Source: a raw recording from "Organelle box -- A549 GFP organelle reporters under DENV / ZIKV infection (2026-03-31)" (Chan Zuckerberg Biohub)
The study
Live A549 human lung adenocarcinoma cells, each well carrying one GFP-tagged organelle marker, were imaged in 3D every 6 hours on a spinning-disk confocal, in two uninfected wells, one Dengue-infected well and one Zika-infected well per marker. The collection allows organelle markers and label-free cell appearance to be compared across these conditions.

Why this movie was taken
It is one of 9 fields from Zika well D5, not selected for what it shows, and may be uneventful. Left: GFP-tagged CLTA, a marker for clathrin-coated vesicles, as a maximum projection that may not span the cells' whole depth; gamma 0.7, brightest parts may saturate. Right: label-free phase of the same field, one plane. Scale 0.352 µm per pixel. There are only 4 frames, at 0, 6, 12 and 18 h after the first; virus was added a few hours before filming, exact time and dose not given. No channel reports which cells are infected. Cells can move, divide or detach unseen between frames. Contrast is fixed; bleaching, drift and focus are uncorrected.

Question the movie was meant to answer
In a well given Zika virus, do the CLTA signal and the cells' appearance in phase change over 18 h, and if so, how?

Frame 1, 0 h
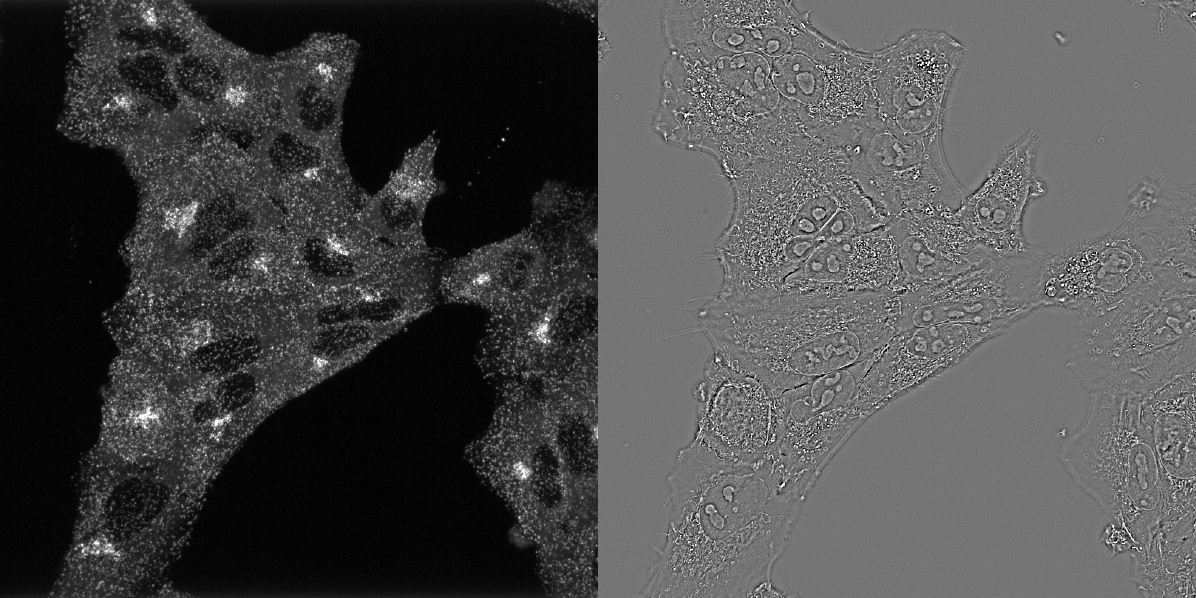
These A549 lung epithelial cells use clathrin at two main sites, and CLTA, the light chain of its three-legged triskelion, marks both. At the plasma membrane, triskelia assemble into pits that take up receptors and cargo within about a minute. At the trans-Golgi network and endosomes, they help sort proteins such as lysosomal hydrolases. Here, fine CLTA puncta cover the cells out to their free edges, probably mostly coated pits and vesicles, while a dense patch beside most nuclei fits the trans-Golgi/recycling region. The haze between puncta is probably unassembled cytosolic clathrin, which the nuclei exclude; the spots over nuclei likely sit on membrane above or below them, merged by projection.

In other work, Zika commonly enters through clathrin-mediated endocytosis, replicates on remodelled ER and matures in virions passing through the trans-Golgi. Late infection can bring vacuoles, rounding and death, so both clathrin pools and cell shape are worth following.

For now the cells look healthy: flat, spread in cohesive islands, with clear nucleoli in phase. One cell at the narrow junction between islands holds coarse perinuclear granules or vacuoles, but this alone does not indicate infection. Entry may already have begun, as virus was added hours earlier, so this is not a pre-infection baseline.

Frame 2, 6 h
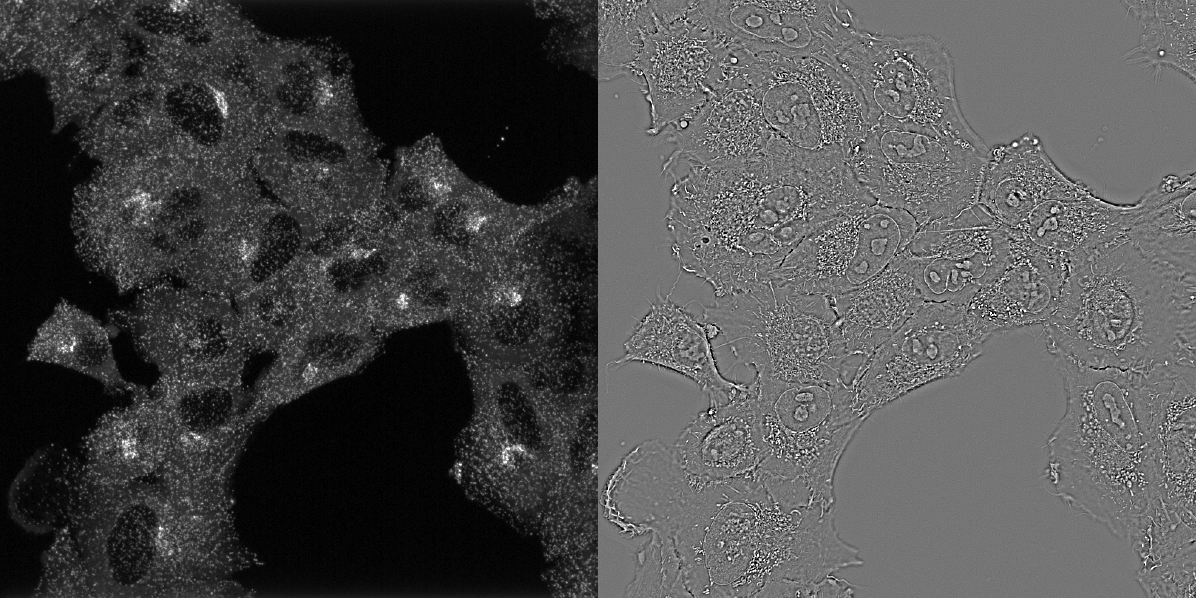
The A549 cells have spent these six hours migrating and rearranging their contacts, while the dense clathrin beside their nuclei has begun to thin out. The narrow junction between islands is now a broad bridge of several cells. At the opposite margin one cell reaches outward on a thin stalk, and gaps have opened between neighbours there. Lower on that margin, a wide sheet with a ruffled edge in phase and sparse, dim CLTA is probably a thin lamella, with little cytoplasm to hold clathrin. Uninfected A549 cells also move like this, so none of it points to Zika.

CLTA puncta still cover the cells with nearly the same contrast, so coated pits and vesicles persist and lost focus is an unlikely explanation for what the patches do. Most cells keep a juxtanuclear patch, but strongly concentrated patches now fill about 0.7% of the cell area, down from about 1.4% at 0 h, judged against each region's own signal, so uniform bleaching is unlikely to account for it. Uninfected fields kept at least three quarters of theirs over the same interval. The trans-Golgi/recycling pool is therefore probably loosening or holding less clathrin; cell flattening could contribute.

Phase shows no widespread rounding or vacuolation. The granule-rich junction cell can't be followed confidently. In other work A549 cells died about 48 h after high-dose Zika (cited in PMC7349056), so early replication could be hidden here.

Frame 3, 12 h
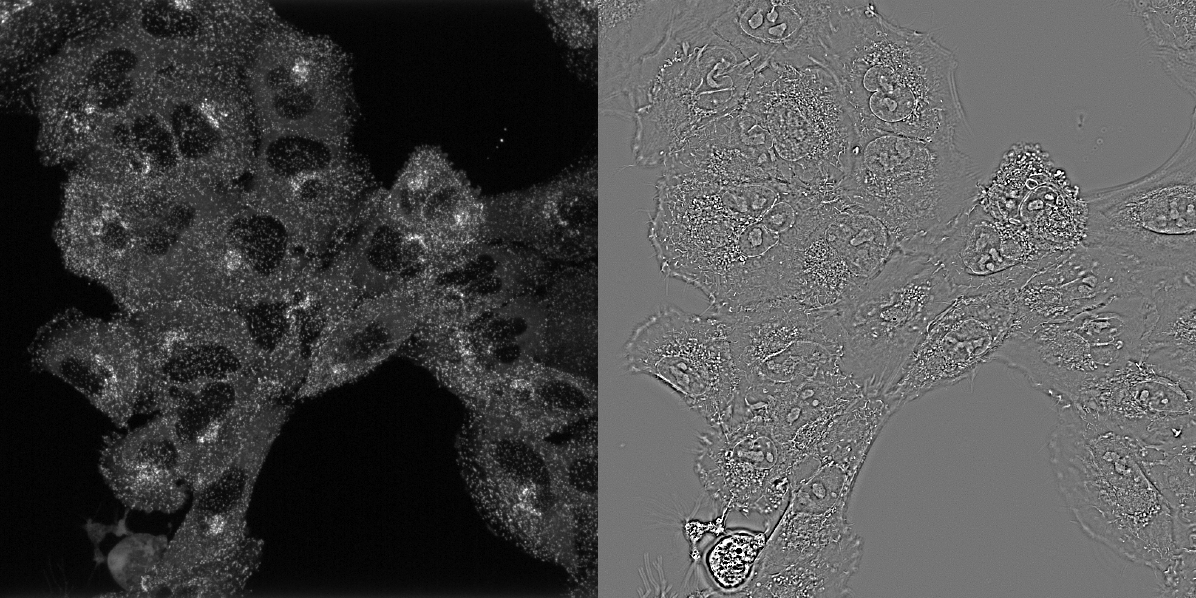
The first clear sign of damage is a single cell at the lower margin, which has rounded up, become strongly refractile and grainy in phase, and is surrounded by blebs or retraction remnants. Its CLTA is smooth and diffuse, and so is the signal in the flatter remnants, so its coats may have disassembled as membrane traffic failed; part of the rounded body may also lie outside the projected depth. The remnants favour death over mitotic rounding. The thin-lamella cell is no longer recognisable there, but I can't tell whether it is the one dying. Zika is one possible cause, but round refractile cells with mostly smooth CLTA also occur in an uninfected well.

On the bridge, two neighbouring cells have probably drawn together into a compact, granular mound with a knobbly edge. The large round outlines in it are mostly nuclei: they enclose nucleoli and exclude CLTA. One small ring about 4 µm across may be a vacuole. Puncta and two bright juxtanuclear patches remain, so the mound keeps both clathrin pools. Uninfected cells contract and turn granular like this too.

Across the field, most cells remain spread with puncta, yet their juxtanuclear patches are weaker and more scattered. Strongly concentrated patches cover about a third of their 0 h share of cell area, whereas uninfected fields keep roughly three quarters or more. Clathrin at the trans-Golgi/recycling region is probably dispersing while peripheral coats persist. The stalked cell has broadened and largely closed its gap, so motility continues.

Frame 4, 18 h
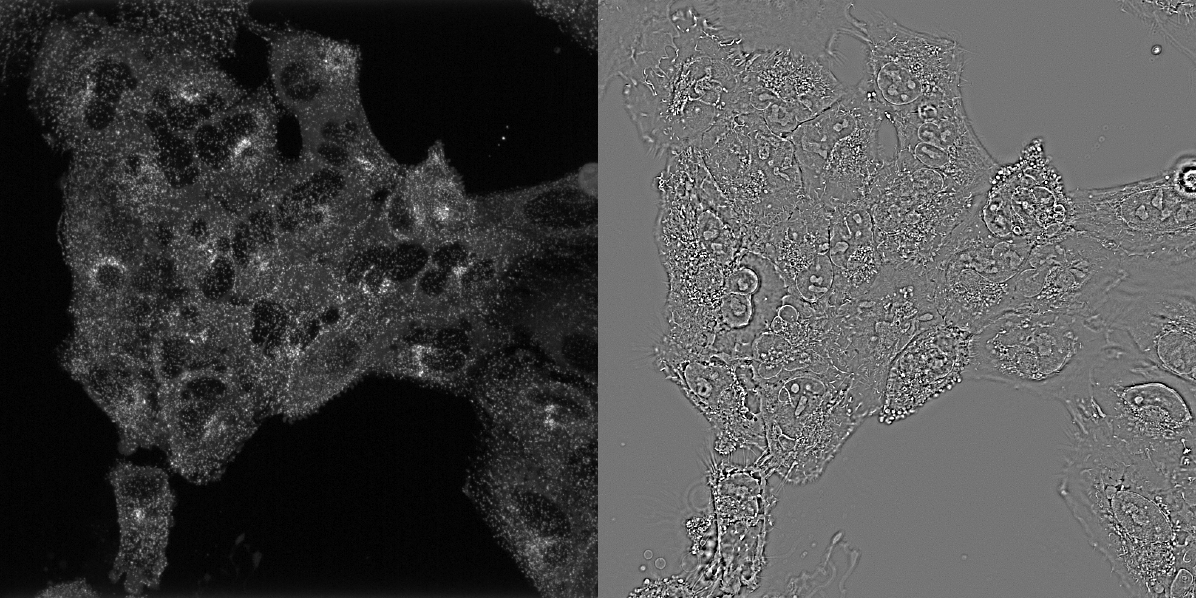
The island's lower margin has pulled back, leaving faint remnants on the bare substrate and one narrow cell beyond a gap. That cell's CLTA puncta and small juxtanuclear patch suggest it still maintains coated membranes. The rounded dying cell is gone, probably detached or fragmented, as granular debris lies nearby.

Contraction now shows in more cells. One on the bridge's lower edge has become compact, coarsely granular and knobbly-edged; its CLTA is hazy with fine puncta and no obvious patch, perhaps from trans-Golgi dispersal or from its greater thickness. The compact mound on the bridge persists with puncta and a bright patch, so its contraction did not lead to rapid death. Another refractile round cell with smooth CLTA has appeared at the far edge, dying, dividing or arriving from outside. Two round bodies about 10 µm across within the island each hold a nucleolus-like body and exclude CLTA as nuclei do, so they are probably rounded nuclei; vacuoles are less likely.

Most cells keep puncta, but the juxtanuclear pool stays weak: strongly concentrated patches cover about 0.4% of the cell area, against 1.4% at 0 h. Two other fields of this Zika well lost a similar share, about two thirds or more, while three uninfected fields lost between a sixth and a little under a half. Knobbly, granular cells and refractile round cells also occur without virus, so the scattered damage can't be assigned to Zika. The patch loss is the better candidate for an infection effect, though it comes from one well with no infection reporter.

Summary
These A549 cells run two clathrin pools: coated pits and vesicles that carry cargo in from the surface, and coats that sort proteins at the trans-Golgi and endosomes. CLTA shows both, as scattered puncta and as juxtanuclear patches. At 0 h the cells were flat and cohesive, and most patches were compact. By 6 h they had migrated and widened the bridge between islands, and strongly concentrated patches covered about half as much of the cell area. By 12 h that share had fallen to about a third; one cell at the lower margin had rounded among remnants with smooth CLTA, probably dying, and two bridge cells had probably drawn into a compact granular mound that kept puncta and patches. By 18 h the rounded cell was gone, the margin had retracted, a compact granular cell occupied the bridge's lower edge, another refractile round cell lay at the far edge, and the patches stayed weak. Puncta kept nearly the same contrast throughout, so coats away from the juxtanuclear region broadly persisted.

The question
The movie answers this partly. The clearest field-wide CLTA change is in the juxtanuclear patches: strongly concentrated ones fall from about 1.4% of the cell area to 0.7%, 0.5% and 0.4% at 6, 12 and 18 h. Each region was judged against its own signal and puncta contrast held, so uniform bleaching and focus are unlikely to explain it. Three fields of the Zika well end with about 26–36% of their starting share, against 56–83% in three uninfected fields, so some loss happens without virus but less. In phase, rounding and granular compaction appear in a few cells at 12 and 18 h; similar cells occur in uninfected wells, so these are not specific. Whether Zika causes the patch loss is not settled: the fields come from one infected well, with no infection reporter or true pre-infection baseline.

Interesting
1. Juxtanuclear clathrin disperses while puncta persist, already by 6 h and more than in uninfected fields. Infection may be loosening the trans-Golgi: dengue and Zika expand and disperse Golgi staining in other cells (PMC8648732), and Golgi stacks were barely visible in Zika-infected glioblastoma cells (PMC8435300). Moderately sure of the change, less of the cause. Test with a trans-Golgi marker, viral staining in the same cells and replicate wells.

2. A cell on the bridge's lower edge already has hazier CLTA than its neighbours at 12 h, and a compact, granular, hazy cell lies there at 18 h. If they are the same cell, clathrin redistribution might precede contraction. Low confidence, since thickness and expression level also alter haze, and uninfected cells contract too. Test with minute-scale 3D imaging, a volume marker and CLTA recovery after photobleaching.

3. Two round bodies about 10 µm across sit together within the island at 18 h. Each holds a nucleolus-like body and excludes CLTA as nuclei do, so they are probably rounded nuclei, perhaps of one binucleate cell; an engulfed neighbour is possible. Test with DNA and membrane dyes, comparing their frequency in uninfected wells.

